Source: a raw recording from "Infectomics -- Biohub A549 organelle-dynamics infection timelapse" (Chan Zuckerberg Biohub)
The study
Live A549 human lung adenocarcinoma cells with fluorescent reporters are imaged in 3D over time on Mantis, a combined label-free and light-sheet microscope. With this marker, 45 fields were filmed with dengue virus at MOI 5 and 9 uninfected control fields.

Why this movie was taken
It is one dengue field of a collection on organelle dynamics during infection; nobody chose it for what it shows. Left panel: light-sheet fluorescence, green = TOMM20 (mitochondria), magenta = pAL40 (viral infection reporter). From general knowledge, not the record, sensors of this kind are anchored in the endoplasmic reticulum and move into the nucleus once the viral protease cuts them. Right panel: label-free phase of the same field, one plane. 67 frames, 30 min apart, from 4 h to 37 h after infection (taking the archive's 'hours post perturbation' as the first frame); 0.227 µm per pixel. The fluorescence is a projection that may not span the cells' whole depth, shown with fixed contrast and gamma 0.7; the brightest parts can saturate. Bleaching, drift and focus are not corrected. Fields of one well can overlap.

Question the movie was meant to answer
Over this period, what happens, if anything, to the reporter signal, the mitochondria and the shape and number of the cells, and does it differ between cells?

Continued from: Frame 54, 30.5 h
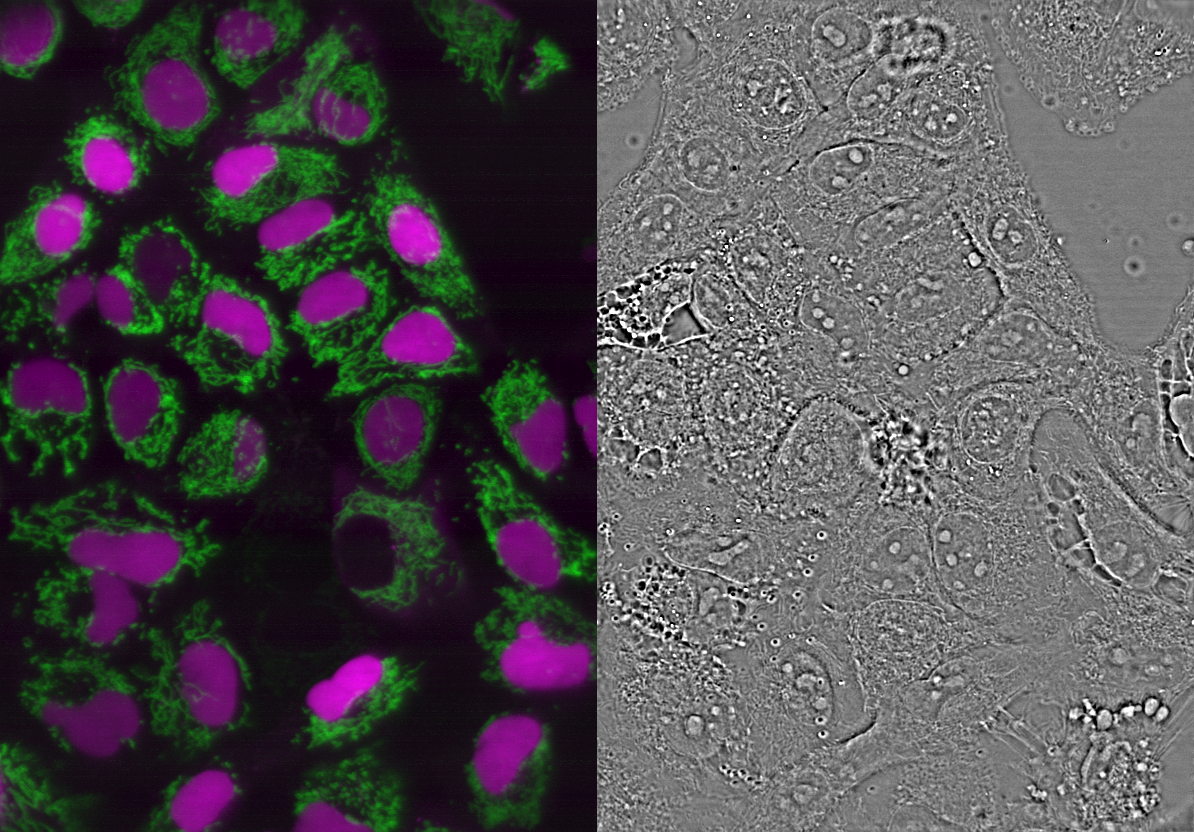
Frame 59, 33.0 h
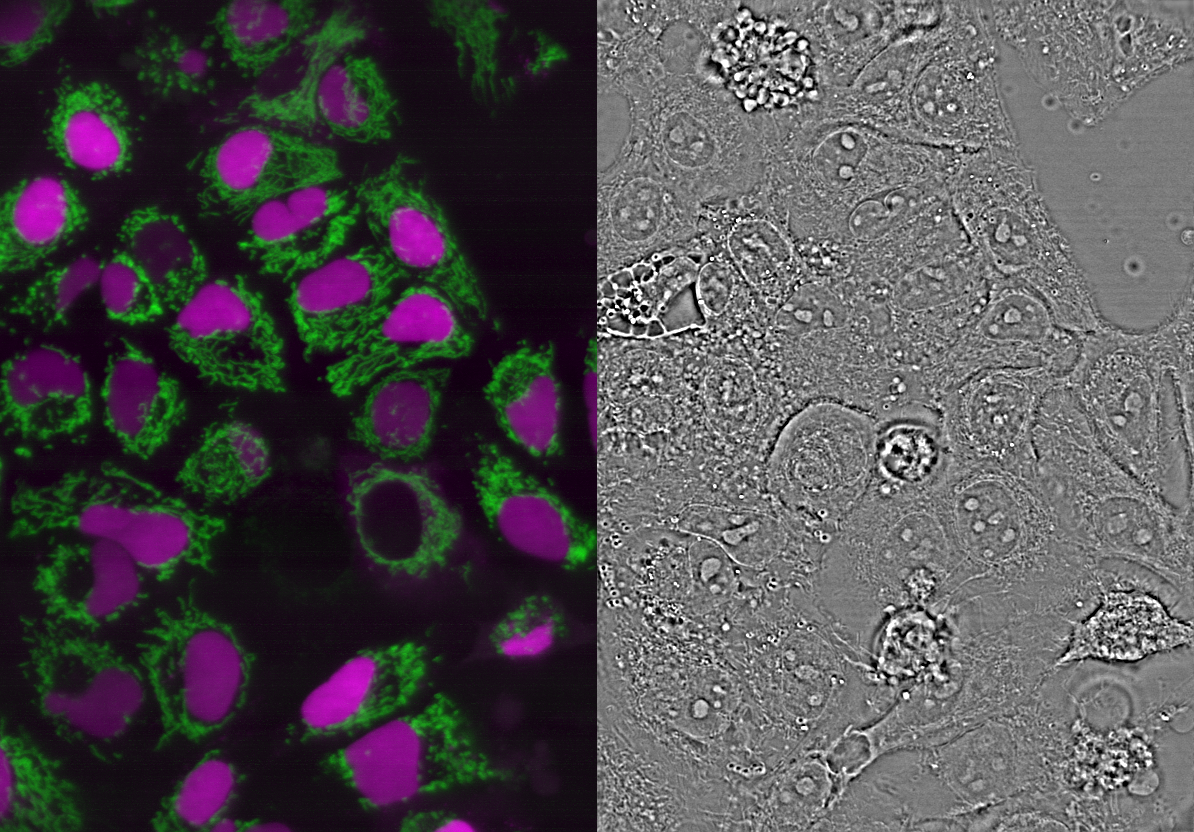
Cell death has accelerated: four cells collapse within two and a half hours. The lower-right corner cell was dying, not preparing to divide. By 31.0 h it is a blebbing mass with a shrunken, bright nucleus and little TOMM20, and by 32.0 h its reporter is only a diffuse haze, probably as envelope and membrane fail. Its neighbour with the multilobed nucleus follows: nucleus and mitochondria compact at 31.5 h, and by 33.0 h it is a granular, shrunken cell still holding condensed reporter. At the top, a flat cell at 32.5 h becomes a blebbing cluster with scattered mitochondrial pieces by 33.0 h. Apoptosis fits best, with mitochondria breaking up during collapse rather than before it.

A TOMM20-poor cell also blebs from 32.0 h with almost no visible reporter, so death does not simply track reporter brightness, and equally bright neighbours survive. The central body stays compact without daughters, strengthening death there.

One island nucleus becomes bilobed without dividing. The spindle-shaped cell still excludes reporter, its mitochondria now encircling the nucleus.

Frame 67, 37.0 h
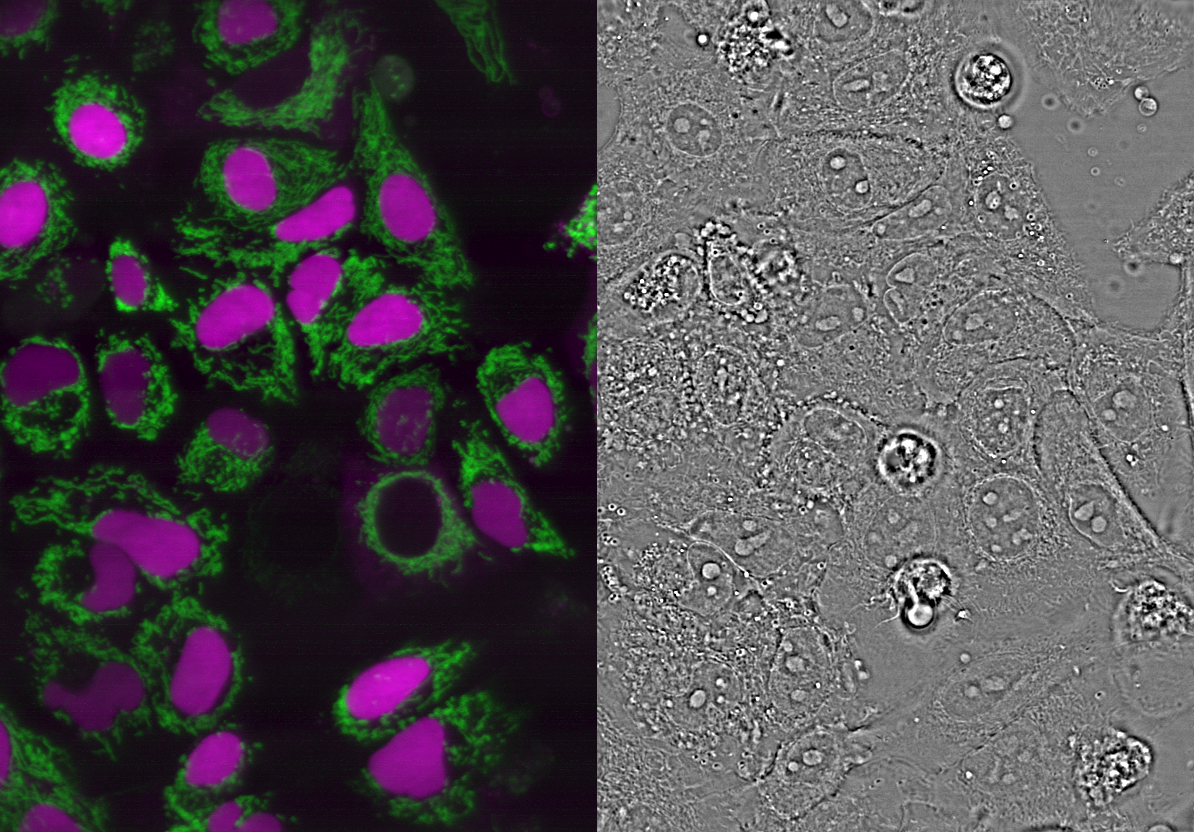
Death continues cell by cell through the island, and no completed division is visible. In the lower-right cell, condensed reporter leaves the nucleus between 33.0 and 33.5 h and spreads through the shrunken body, then fades as blebs separate by 35.5 h. Loss of the nuclear barrier followed by leakage through a failing plasma membrane would explain this order. An upper-right island cell, flat at 33.5 h, is blebbing by 34.5 h and ends as a compact sphere with faint TOMM20.

At the left edge, the lacy pockets give way to granular, blebbing bodies. Two cells there lose nearly all fluorescence, while a contracted neighbour keeps its reporter-filled nucleus. The loosening I called reversible can therefore also precede death.

Many strongly reporter-positive cells survive with threadlike mitochondria, and the bilobed island nucleus smooths into a narrow, elongated one. Two cells keep the nucleus dimmer than the cytoplasm to the end, with little or no protease activity: the spindle-shaped cell, and a wedge-shaped cell at the top of the island. Uninfected fields of the experiment hold reporter out of nearly all nuclei through 37 h, so the nuclear shift belongs to infection. It long precedes death without setting its timing.

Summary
Dengue makes a polyprotein at the ER, and its protease should free an ER-anchored reporter to enter the nucleus. At 4 h reporter was mainly cytoplasmic. It filled the first nuclei between 7.5 and 9 h, many by 11 h and most by 16.5 h, including nuclei of cells that had not divided; one cell began only near 17 h. Activated cells still divided, repeatedly until about 18.5 h. The last division, near 24.5 h, was that late responder's. Each time the reporter dispersed as the nuclear envelope opened and refilled the daughter nuclei within about an hour, while mitochondria shortened and then lengthened again. From about 15 h many interphase nuclei became notched, lobed or crescent-shaped yet retained reporter; this was commonest near 18 to 20 h and had eased by 37 h. A first cell probably died around 21 h and another at 29.5 h. Deaths then accumulated from 31 to 37 h, with blebbing, loss of fluorescence and compact granular remains. Many activated cells survived with threadlike mitochondria.

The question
The movie answers much of it. Reporter moves from cytoplasm to nucleus in most cells, at different times and strengths (4.0, 11.0 and 16.5 h), while two cells, one spindle-shaped and one at the island's top, never accumulate it through 37.0 h. Infection explains the shift: in three uninfected fields (one well) the typical nucleus stays at 0.5 to 0.7 of its cytoplasm throughout, while a second dengue field fills as this one does. A similar sensor shifts from about 8 h in dengue-infected cells and not in mock (PMC9640912). Mitochondria show no general, lasting fragmentation; short pieces accompany mitosis or collapse, except in a left-island cell beaded from 12.5 h. TOMM20 dims about as much in uninfected fields. Division first adds cells; later about nine blebbing deaths remove some (33.0 and 37.0 h). Uninfected fields show at most a few such bodies and still divide late, so late loss and the end of division are probably infection effects, though few fields were compared. Death does not simply follow reporter brightness, and the TOMM20-poor cells show too little reporter to judge.

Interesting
1. Interphase nuclei deform reversibly beside sparse-centred mitochondrial rings. Zika and dengue can build ring-shaped juxtanuclear compartments, and Zika's bends the nucleus (PMC8699624). Yet uninfected fields also hold kidney-shaped, heart-shaped and bilobed nuclei, so deformation is not specific to infection and centrosome-linked forces or crowding may suffice. Staining NS3 or double-stranded RNA, ER, Golgi and centrosomes, with nuclear shape scored blind in both conditions, would show whether virus adds anything.

2. Cells complete mitosis with reporter already nuclear, and the strongest early responder's daughters stay bright. Division may pass protease and viral RNA to both daughters, so clonal inheritance could shape later variation. Mitosis is certain, viral inheritance only a guess. Lineage tracking with endpoint viral RNA staining, and a cleavage-resistant reporter, would test it.

3. Two cells keep reporter out of the nucleus for 33 h among activated neighbours, and another held out until about 17 h before filling strongly without division. The two may be uninfected, restrict replication or carry a faulty reporter; their exclusion is clear, the reason unknown. The late one shows that delay alone is possible. Endpoint staining for viral RNA, NS3, interferon-stimulated genes and reporter integrity would distinguish these.

